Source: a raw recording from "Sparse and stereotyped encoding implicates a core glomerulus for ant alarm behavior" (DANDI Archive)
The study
The authors image odour-evoked calcium signals in the antennal lobe, the first smell centre of the brain, in living clonal raider ants (Ooceraea biroi). They give alarm pheromones, general odorants or paraffin oil (negative control), and ask how alarm pheromones are represented across glomeruli and how alike this is between individuals.

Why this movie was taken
It is one of many recordings, from the unilateral alarm pheromone set; nobody chose it for what it shows. A worker 97-104 days into adulthood (ObirOrco-QF2, 15xQUAS-GCaMP6s, ie1-DsRed) received 3% 4-methyl-3-heptanol, an ant alarm pheromone, from 2.3 to 7.3 s. GCaMP6s in olfactory sensory neuron axons brightens as calcium rises. Right antennal lobe; up is lateral, right is anterior. Left panel: fluorescence, dim planes brightened. Right panel: rise over the first two volumes, black 0% or less to white +150%; falls are not shown, and movement or depth drift can cause speckle, patches or bright edges. Two-photon maximum projection of 8 of 33 planes (35-140 µm deep, 15 µm apart), so depth is lost; sideways movement corrected plane by plane, bleaching not. 40 frames, about 1.2 s apart, 0 to 47.18 s; 0.385 µm per pixel.

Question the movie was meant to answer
Does fluorescence in the antennal lobe change around the odour stimulus, and if so where, when and for how long?

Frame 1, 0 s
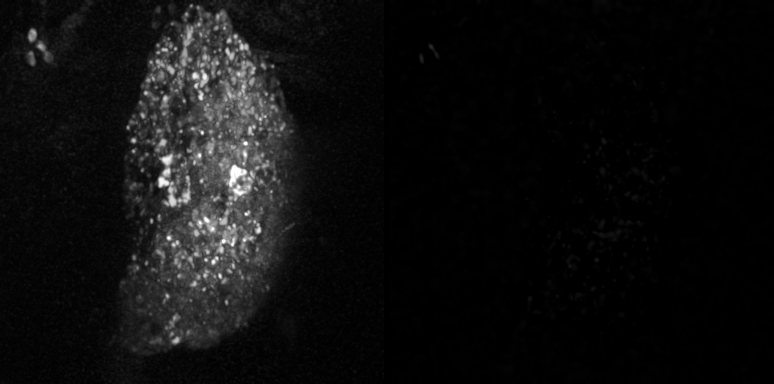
The antennal lobe is at rest here, about two seconds before the pheromone arrives. Olfactory sensory neurons in the antenna send their axons into this lobe, and those using Orco, the co-receptor for odorant receptors, carry GCaMP6s. In insects generally, axons from neurons sharing a receptor converge on one glomerulus, where they contact projection neurons and local interneurons; clonal raider ants have around 500 glomeruli. When an odorant opens receptor channels in the antenna, spikes travel down the axons and calcium enters their terminals, so the GCaMP6s signal reports sensory input to the lobe rather than its output.

Resting GCaMP6s already outlines the lobe as an elongated mass of neuropil, with fine puncta that are probably axon swellings and terminals. A few intense clumps in the middle need not be active: they could be dense axons, high expression or accumulated indicator. The separate bright bodies on the posterior-lateral side lie outside the lobe, and their identity is unclear. Almost no rise registers in the lobe, as expected when this volume helps define the baseline; the faint specks fit noise or slight movement.

The test is whether 4-methyl-3-heptanol recruits few glomeruli or many, and how long their calcium stays raised.

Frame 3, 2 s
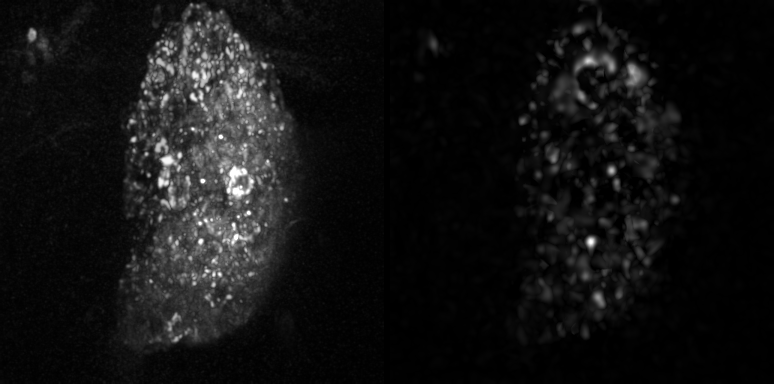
The pheromone is only just being switched on, and the lobe most likely shifted in depth here; a sensory response is not yet clear. The shift began before the odour: by about 1 s the intense anterior clump had opened from a partly filled mass into a ring and some of the bodies outside the lobe had dimmed, although the axon terminals showed only faint patches of rise. In a second, larger step at about 2.4 s, scattered specks of apparent rise appear through most of the lobe, the clump's ring thickens, and three of the four outlying bodies are faint while one stays bright. Calcium entry in sensory axons would not explain those changes together, but tissue sliding through the focal planes would. Since the sliding started before the valve opened, sensing the pheromone cannot be its only cause; spontaneous head or muscle movement is more likely.

The crescent and neighbouring patches near the lateral end are broader than the specks. They could be early calcium entry into a few glomeruli, or edges from the shift. Real input should strengthen there and stay put while the pheromone flows.

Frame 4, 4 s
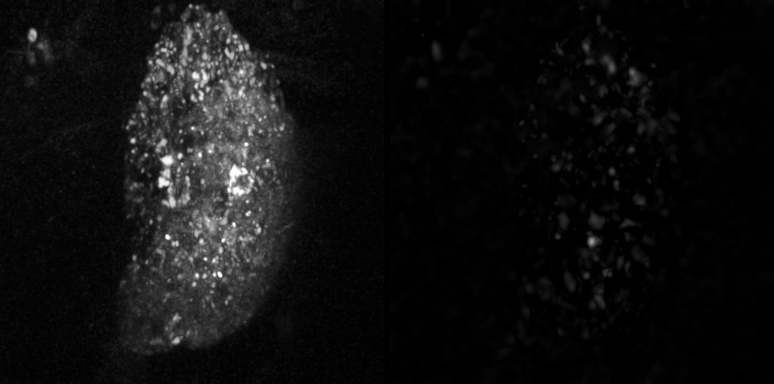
With the pheromone flowing for little more than a second, the sensory axons still show no clear, sustained calcium rise. Most of the apparent rise at 2 s fades within one volume. The crescent is nearly gone, leaving a dim streak at its anterior end, and the scattered specks weaken together. Adapting receptor neurons or GABA-mediated inhibition of their terminals could cut calcium entry during an odour, but GCaMP6s usually dims too slowly for such a widespread collapse. The lobe sliding part of the way back fits better. It has probably not returned fully, because the intense anterior clump is still a ring.

The crescent therefore now looks more like an edge from that shift than early input. The patch beside it stays in place but weaker, so it remains only a candidate glomerulus. A few faint, broader patches posterior to the ringed clump's level or medial to it could be weak input or leftover shift; strengthening over the next volumes would favour input.

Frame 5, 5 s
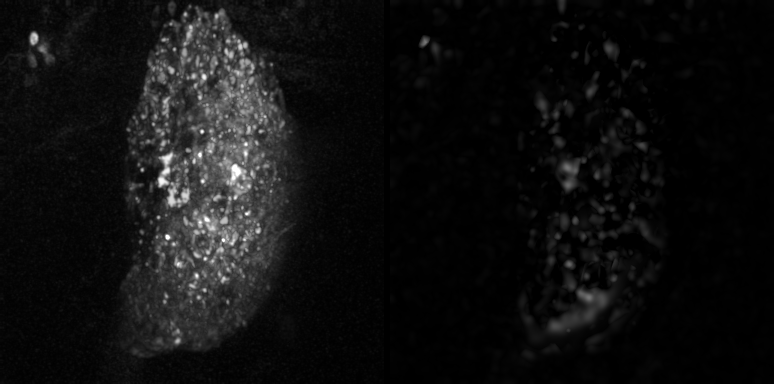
The lobe has most likely shifted in depth again nearly 3 s into the pheromone, so sensory input remains possible but unproven. The intense anterior clump changes from a ring back to a filled mass, the posterior clump changes shape, the outlying posterior-lateral bodies brighten, and many small rings appear in the medial half. Calcium entry into Orco axons would not reshape all of these together, but bringing other planes into view would. The new patch of apparent rise lies on the reshaped posterior clump and is therefore suspect.

A broad, diffuse band appearing near the medial end is a better candidate. Its smooth spread differs from the scattered specks and could be calcium entering terminals in one or several neighbouring glomeruli. However, it runs roughly along the lobe's curved border, as a movement edge might, and has no obvious counterpart in the fluorescence. The earlier faint patches did not strengthen together, which weakens the case for input there. Persistence of the medial band while the clumps hold their shape would favour a response.

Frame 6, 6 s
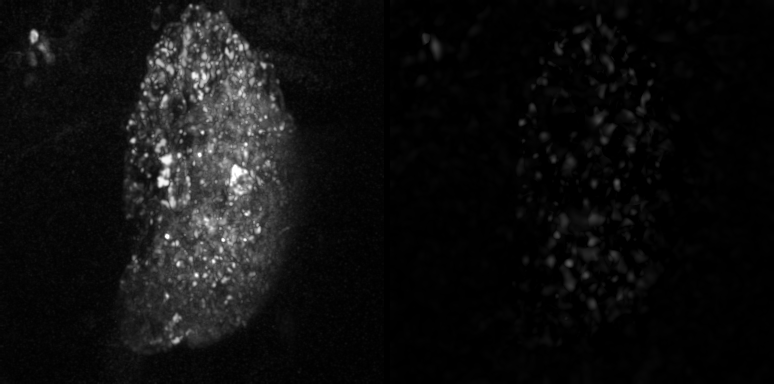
The medial band has failed its test, so about 4 s into the pheromone the sensory axons still show no convincing calcium response. The band vanishes within one 1.2 s volume although odour is still flowing, and the patch on the posterior clump goes with it. A brief burst of input followed by adaptation or presynaptic inhibition is conceivable, but GCaMP6s would usually leave a fading trace in the same terminals.

Another depth shift explains more: the posterior clump breaks up and its lower part dims, while the small rings in the medial half give way to compact puncta. The anterior clump stays filled, so this is not simply a return to the earlier position.

One small spot and a short streak beside it, toward the medial end, keep their places from 5 s. They look closer in size to axon swellings than to a whole glomerulus, so local input or a residual shift both remain possible.

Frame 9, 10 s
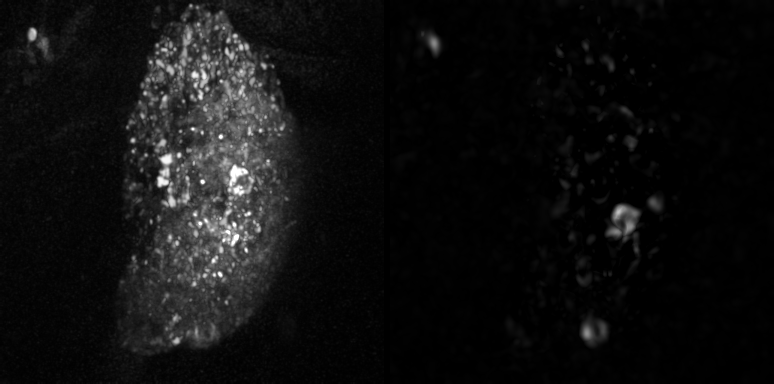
The sensory axons now show the first convincing calcium response, in a few separate patches rather than across the lobe. The strongest, just medial to the anterior clump, is about 11 by 15 µm including a small spur; a ring-shaped one near the medial end is about 10-12 µm across. Both are plausible sizes for a glomerulus. A weaker, smaller one sits at the anterior edge. The medial patch appears faintly at about 7 s; the other two are recognisable by 8 s. All strengthen in place by 10 s while the scattered specks fade, as expected if pheromone-sensitive axons drive selected glomeruli. In other recordings of this species, too, only a few of about 500 glomeruli respond to alarm pheromones (PMC11265976).

The anterior clump is a ring again, so the lobe has moved, but it now closely matches its view at 1 s, before the odour. Between those two matched views the patches go from 1-3% to about 30-50% rise while the tissue around them hardly changes, so a depth shift cannot explain them.

The growth continues after the nominal odour end at 7.3 s. Delayed arrival, lingering odour and slow GCaMP6s could all contribute. The small spot held over from 5 s fades, weakening it as a candidate for input.

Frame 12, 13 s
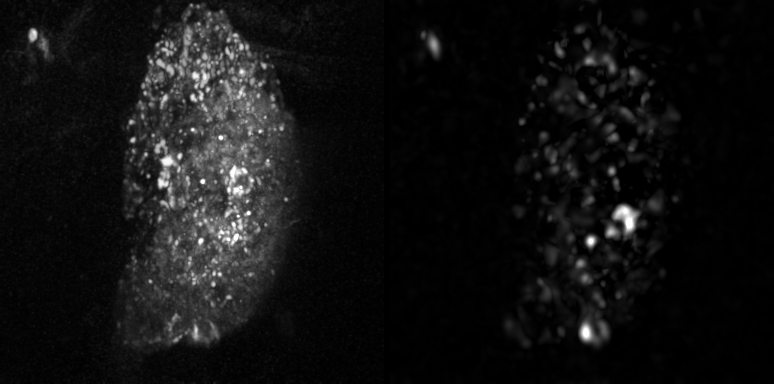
The two strongest glomerular responses keep their raised calcium to 13 s, nearly 6 s after the nominal odour end, as expected from selective input by pheromone-sensitive axons. The patch medial to the anterior clump climbs from about 50% to over 80% and the one near the medial end from about 30% to 60%, while the weaker anterior-edge patch fades slightly. GCaMP6s decay alone would not explain continued brightening, so late or lingering odour or prolonged receptor-neuron firing is probable.

Both patches have darker interiors. In honeybees, sensory axons end mainly in the outer rind of a glomerulus, so these could be active rinds, though movement edges can look similar.

Scattered rises return across the lobe at 11 s, ease at 12 s and increase at 13 s. Delayed, widespread input is possible, but a renewed depth shift fits better: by 13 s the lobe closely matches its view at 2 s, with the same amount of speckle and the same compact spot beside the stronger patch, which had shone equally then. The two patches do not follow that pattern. In the 2 s view they were near 13% and 6%, so the shift can supply only a small part of their present brightness.

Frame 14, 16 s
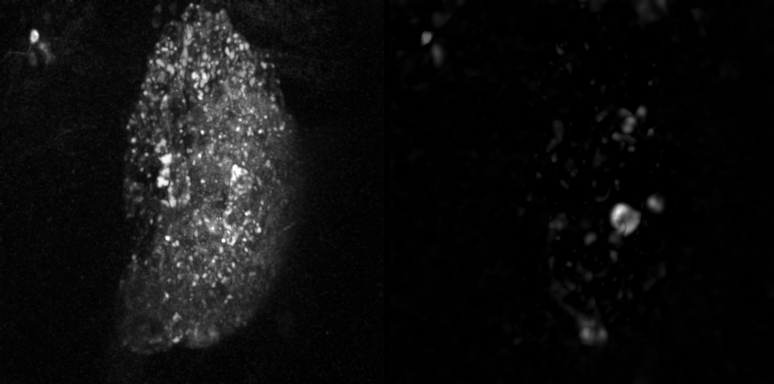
Calcium stays raised in selected glomeruli nearly 9 s after the nominal odour end, and the patch medial to the anterior clump is the strongest evidence for input from pheromone-sensitive axons. Between 15 and 16 s the scattered rises collapse and both intense clumps change shape, so the lobe shifted depth again, back to nearly the view it had at 6 s, before the response. In that same view the patch now stands at about 64% against 6% then, so calcium rather than position lifts it. It also resolves from an irregular shape into a round body about 12 µm across with a brighter rim, as expected if active terminals line a glomerulus. It is somewhat dimmer than at 13 s, from calcium clearance, the shift or both.

The anterior-edge patch strengthens and becomes compact, so its slight fade at 13 s was not a lasting decline. The patch near the medial end drops sharply in one volume, mostly because of the shift, yet it too remains well above its 6 s level, at about 27% against 1%. The spot beside the strongest patch largely fades, supporting a movement origin. A new cluster of small spots in the lateral half appears with the shift and remains suspect.

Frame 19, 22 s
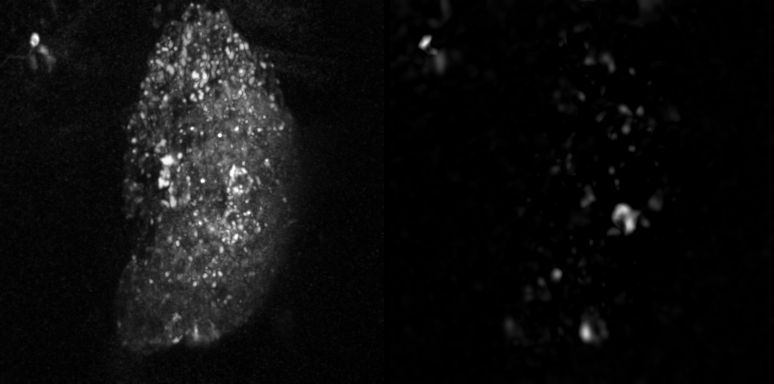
Calcium remains raised in a few glomeruli nearly 15 s after the nominal odour end, while small movements change how much of each is seen. The lobe keeps almost the same view at 17-19 and 22 s, and slips away from it at 21 s. The patch medial to the anterior clump persists throughout, round with a rim or uneven and notched. Between the matching views its rise falls by about a fifth, from 69% at 17 s to 54% at 22 s. The whole lobe also dims by about 5%, and relative to that the patch hardly changes, so bleaching may account for much of the apparent decline. Calcium is therefore clearing slowly at most, which fits continued receptor-neuron firing or lingering odour.

The medial-end patch brightens when the anterior-edge patch weakens, and the reverse, so part of their change at 16 s was probably positional rather than decay or recruitment. A spot about 4 µm across appears posterior-medially at 17-18 s and persists through the movements; it could be local terminal input, but its late onset makes a direct odour response doubtful.

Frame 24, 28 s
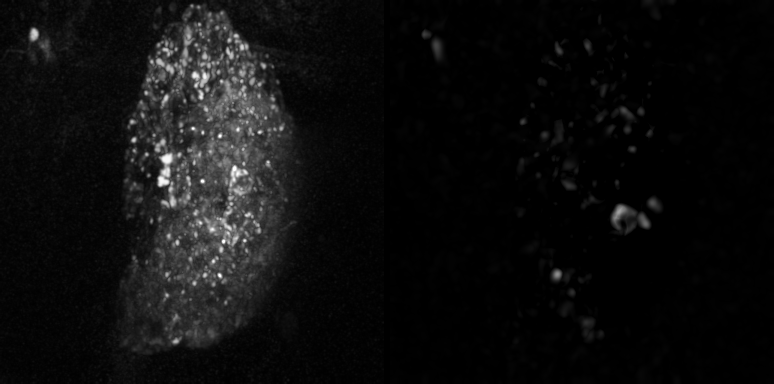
Calcium is probably clearing slowly from the responding sensory terminals, yet the glomerulus medial to the anterior clump remains raised about 21 s after the nominal odour end. Its patch holds its place and dims from about 54% at 22 s to 32% at 28 s, with a rim and darker interior clear at 28 s, as expected if terminals line its outer part. A lasting depth offset is not the explanation: at 24 s the lobe swings back close to its views at 5-8 s, and the patch is still at about 31%, against 7-8% at 5 and 7 s. GCaMP6s decay alone is unlikely to last this long, so lingering odour or continued receptor-neuron firing remains likely.

The medial-end patch falls further. It dims across similar views at 22, 25 and 27 s, which suggests some real decay. Its breakup at 28 s comes as the anterior-edge patch and the spot beside the strongest patch brighten, so that last step is probably positional. A double patch beside the posterior clump lasts one volume at 24 s, as it did at 5 s, and also fits movement.

The posterior-medial spot hardly changes, so bleaching alone poorly explains the other declines. With no matching decay, it also remains a doubtful odour response.

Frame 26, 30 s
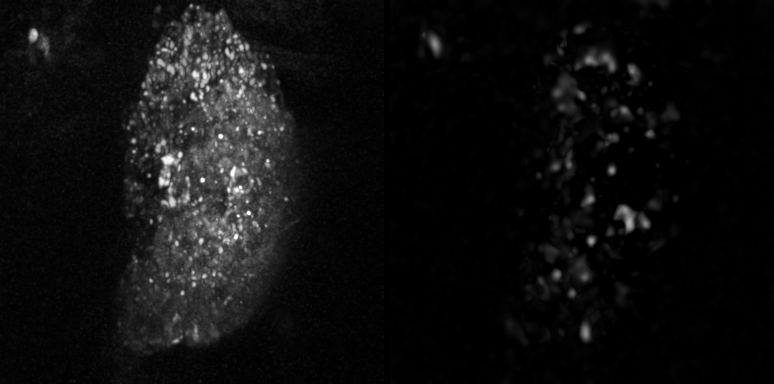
The lobe has most likely shifted in depth again, about 22 s after the nominal odour end, rather than received a new wave of sensory input. An arc and a broad patch near the lateral end appear at 29 s, and by 30 s rises are scattered through most of the lobe. The clumps change shape over the same two volumes, and the view moves back toward that of 2 s. Late receptor-neuron firing could recruit many glomeruli, but would not reshape those structures. The arc lies just where the short-lived crescent did at 2 s, and a similar arc also forms in this ant when it is given 6-methyl-5-hepten-2-one, so it marks tissue coming into view rather than pheromone input.

The glomerulus medial to the anterior clump remains raised, but its rim opens into a notched shape, as in earlier shifted views. At the medial end a short bright streak, one side of the ring-shaped patch seen since 10 s, comes back into view and makes a compact spot as the anterior-edge patch fades; this repeats their opposite, positional changes and shows that the medial-end terminals are still raised. The posterior-medial spot persists, slightly weaker.

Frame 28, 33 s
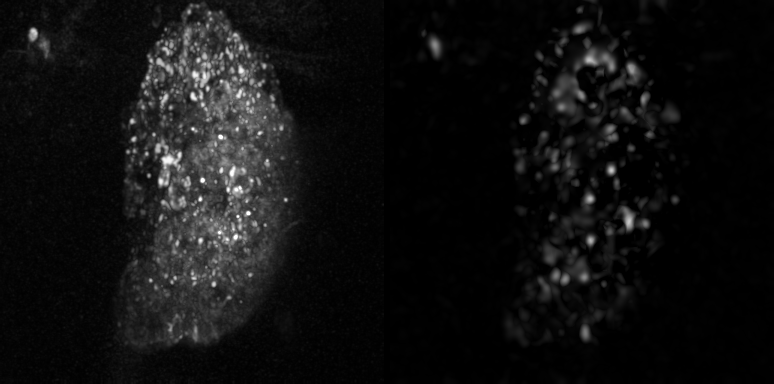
The lobe has most likely moved further from its baseline depth, about 25 s after the nominal odour end, and no new sensory input can be identified. Scattered rises increase modestly at 31 s, then spread through nearly the whole lobe at 33 s, including its lateral and posterior borders. Over the same interval the anterior clump's ring breaks into separate puncta, and at 33 s the dense lower part of the posterior clump opens into a pale hook.

The lateral arc extends around a dark centre and the broad patch beside it brightens. Both have now lasted several volumes, which fits a sustained depth offset better than late axon firing, because they grow with the specks.

The glomerulus medial to the anterior clump stays raised but narrows as its posterior part fades. Its views at 31 and 33 s resemble the one at 2 s, before the response, when the same place stood at about 13%; it now stands at about 32%. Calcium therefore probably remains raised in its terminals some 25 s after the odour, well below its peak. The medial-end spot persists, slightly dimmer.

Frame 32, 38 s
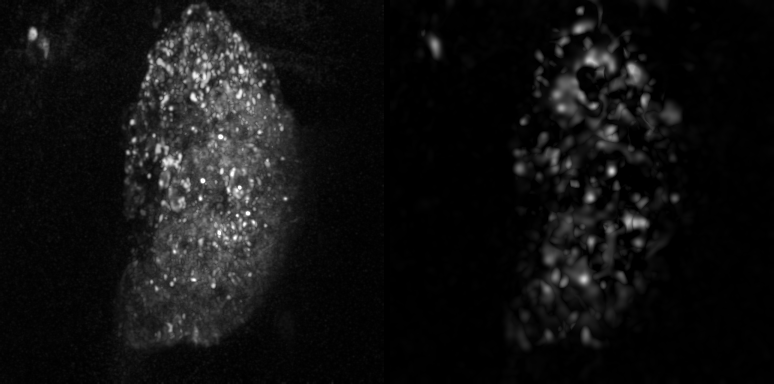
The lobe most likely stays away from its baseline depth and drifts a little further, so about 30 s after the nominal odour end no new sensory input can be identified. Scattered rises strengthen slightly across the lobe, while the anterior and posterior clumps largely keep the shapes they took at 33 s. Around 35 s a medial spot brightens over a single punctum, which fits tissue sliding into focus better than calcium entering many terminals. A faint curved streak that appears in the middle of the lobe at 36 s is also suspect.

In this nearly steady view, the medial-end terminals lose signal: their spot falls by about a quarter, from 48% to 36%, while the specks around it grow. That opposite direction makes continued calcium clearance there likely. The glomerulus medial to the anterior clump remains raised, but its medial part shrinks while its signal joins the neighbouring anterior spot. Different slices of the same terminals, or of adjacent glomeruli, would explain this reshaping, and its mean rise changes little, from about 32% to 28%. The lateral arc and its broad neighbouring patch persist, the patch slightly fuller, as a sustained offset would produce.

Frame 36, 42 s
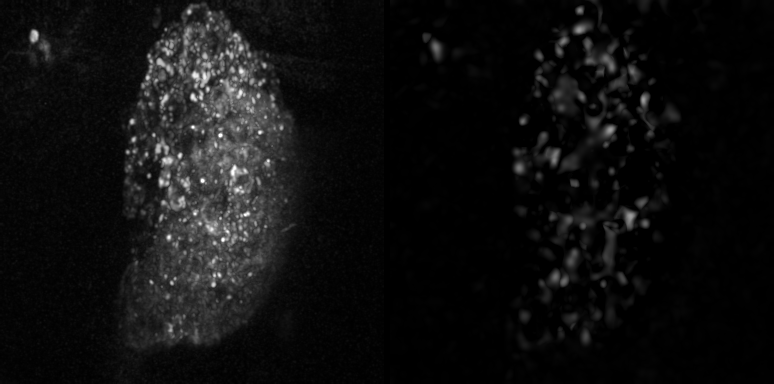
The lobe most likely slides abruptly part of the way back toward its baseline depth at 42 s, about 35 s after the nominal odour end. From 38 to 41 s little changes beyond slight dimming. Then, within one volume, the scattered rises thin across the lobe, the anterior clump becomes more of a ring again, a short streak stands out anterior to the lobe, and the medial bright spot disappears along with the punctum beneath it. Calcium clearance alone would be more gradual and would not reshape these structures.

The lateral arc breaks up in the same step and its broad neighbour dims, making late axon activity there less likely. The curved mid-lobe streak gives way to an oblique one, so it too was probably positional.

The glomerulus medial to the anterior clump changes outline to a notched wedge, but its mean rise barely moves, from about 26% to 25%, while its surroundings thin. Some calcium probably remains in its terminals. The medial-end spot has fallen further, from 36% at 38 s to about 21%, most of it in the steady view before the shift, so those terminals are probably still clearing calcium.

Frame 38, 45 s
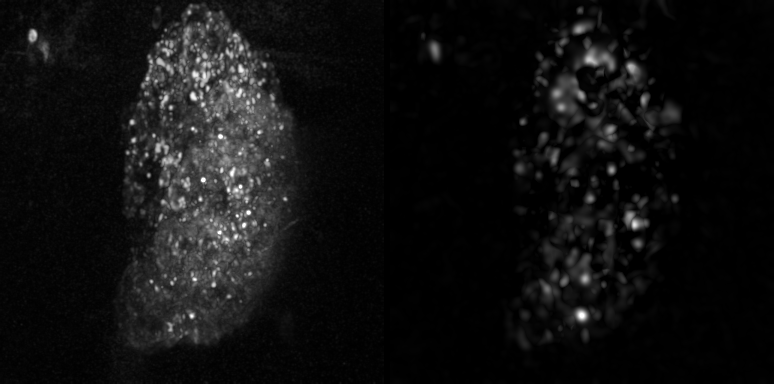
The lobe most likely slides back toward the offset position it held before 42 s, now about 37 s after the nominal odour end. By 44 s the earlier medial spot returns together with the punctum beneath it, the lateral arc re-forms around its dark centre beside its broad patch, and the anterior clump breaks into puncta again. The oblique mid-lobe streak fades in the same volume. That the same structures vanish and return together strengthens the case for movement over repeated axon firing. By 45 s the view is almost that of 41 s.

One change does not fit the return. About 14 µm more medial than the earlier spot, a new compact spot some 5 µm across appears at 44 s and by 45 s is the brightest point in the lobe, over a punctum that was dark at 41 s although the tissue around it looks the same. A local calcium event in one axon swelling is possible, as is a bright structure moving by itself. Coming so late and in a single spot, it is unlikely to be a direct odour response.

The glomerulus medial to the anterior clump keeps about the same mean rise, near 27%, with a compact bright spot inside its wedge; this gives no evidence of renewed calcium entry.

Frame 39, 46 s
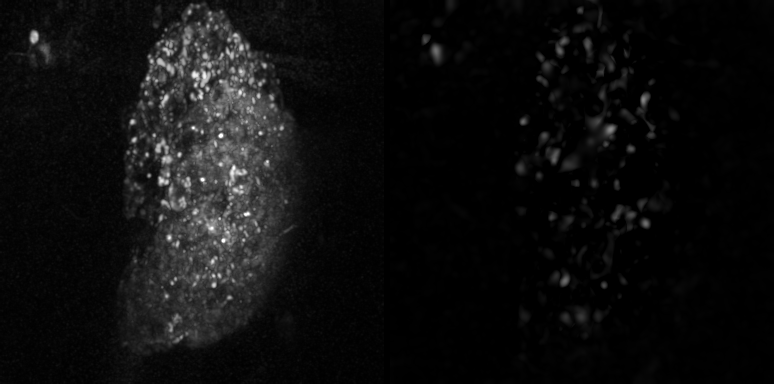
The lobe most likely slips back toward the depth it reached briefly at 42 s and a little nearer to baseline, about 39 s after the nominal odour end, so this widespread dimming is not a simple clearance of calcium. Within one volume the lateral arc and its broad neighbouring patch collapse, the earlier medial spot disappears along with its punctum, and the oblique mid-lobe streak returns. The same set of changes at 42 s reversed by 44 s, so this repeat further weakens the case for late axon firing in those places. The newer, more medial spot also falls sharply, though its punctum stays faintly visible; whether it dimmed or slid away is unclear.

The glomerulus medial to the anterior clump loses its wedge, leaving only small, weak spots no stronger than others nearby. Its mean rise is about 14%, against 25% in the similar view at 42 s, and the medial-end site is down to a few per cent. Some of this loss is probably real clearance, so both sets of terminals are nearing rest, but the shift prevents timing the step exactly. The best evidence for pheromone input remains the few patches that grew in place from about 7 to 10 s, with at least one persisting for tens of seconds.

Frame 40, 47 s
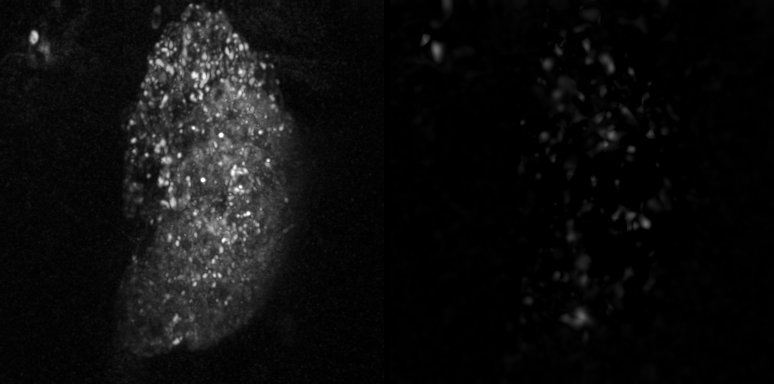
The lobe has most likely shifted again, nearly 40 s after the nominal odour end, closer to its baseline depth. Scattered rises thin further, the oblique mid-lobe streak breaks up, and the anterior clump opens into a more broken ring. Such a patchwork loss within one volume is too abrupt and widespread for calcium clearance alone.

This shift also brings back roughly the view of 23-28 s, which allows a fairer comparison of the responding terminals. The glomerulus medial to the anterior clump, at 47% and 32% in those views, is now near 9%, and the medial-end site has gone from 22% and 8% to about 4%. Before the response both stood at a few per cent, so their sensory terminals are probably close to rest. Small spots persist just anterior to the first glomerulus. The compact spot that stands out medially is the one that appeared at 44 s; it lies about 7 µm from the medial-end site and is not that glomerulus recovering.

Overall, 4-methyl-3-heptanol probably drove a few glomeruli, starting at about 7-8 s, outlasting the odour by more than 20 s and fading close to rest by the end. Repeated movement leaves the response's full extent and strength uncertain.

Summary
Olfactory sensory neurons carry odour signals from the antenna into the antennal lobe, where GCaMP6s reports calcium in their axons. At 0 s the lobe was at rest. Pheromone flowed from 2.3 to 7.3 s, but the scattered rises through 6 s came with reshaped axon clumps and mostly fit depth shifts. From about 7-8 s, a few patches grew in place: one medial to the anterior clump, one near the medial end and a weaker, smaller one at the anterior edge. Pheromone-sensitive axons probably drove them.

The first two brightened until about 13 s, to roughly 80% and 60%. When the lobe returned to views it had held before the response, as at 10, 13, 16 and 24 s, these sites were still raised above their earlier level, so movement does not explain them. They then faded slowly, the first to about 32% at 28 s. From 29 to 41 s a larger offset spread apparent rises across the lobe, as at 38 s; they collapsed at 42 s, returned by 44 s and collapsed again at 46 s. A single bright spot at 44-45 s does not follow these shifts and is unexplained. At 47 s the first two sites were close to rest, at about 9% and 4%.

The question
The movie answers this for where and when, and roughly for how long. Fluorescence rises in two small regions, medial to the anterior clump and near the medial end, and less securely at the anterior edge. The rise begins at about 7-8 s, some 5 s after nominal odour onset, and is clear from 10 to 28 s. The 16 s frame is the fairest view of the first patch, since it matches the 6 s view, where nothing was yet raised. That patch is still above its matched earlier level at 31-33 s and near rest by 47 s. The widespread rises at 2 s and from 29 to 45 s are mostly movement. A second 4-methyl-3-heptanol trial in the same ant raises the same two main sites, starting 2-4 s earlier, while a 6-methyl-5-hepten-2-one trial shows speckle and drift but no such patches. This supports an odour response, but no paraffin oil trial was available. Weak responses could be hidden, and decreases are not displayed. Sparse responses agree with other recordings of this species, where only a few of about 500 glomeruli respond to alarm pheromones (PMC11265976).

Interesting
1. The strongest patch starts as the nominal odour ends and outlasts it by at least 24 s. Odour may arrive late and linger, or receptor neurons may keep firing. A slow rise and long plateau also follow ethylpyrazine in another ant, so the delivery or preparation may contribute. Confidence is high for persistence, low for cause. Measuring odour at the antenna and recording sensilla would separate these.

2. This patch often has a bright rim and darker interior, as at 16 and 28 s, and the medial-end patch is a ring at 10 s. Sensory terminals may line the outer part of the glomerulus, leaving its core to other neurites. Confidence is low to moderate, because shifts also make rings. Finer depth sampling with synaptic and projection-neuron labels would test it.

3. The lobe moves repeatedly between similar depths, beginning by 1 s, before the odour, and again long afterwards. Similar shifts occur in this ant's 6-methyl-5-hepten-2-one trial, so muscle or gut movement unrelated to alarm is the simpler cause. Confidence is high for movement, low for any link to pheromone. Filming the body during pheromone and paraffin oil trials, with a stable red reference in the lobe, would test it.

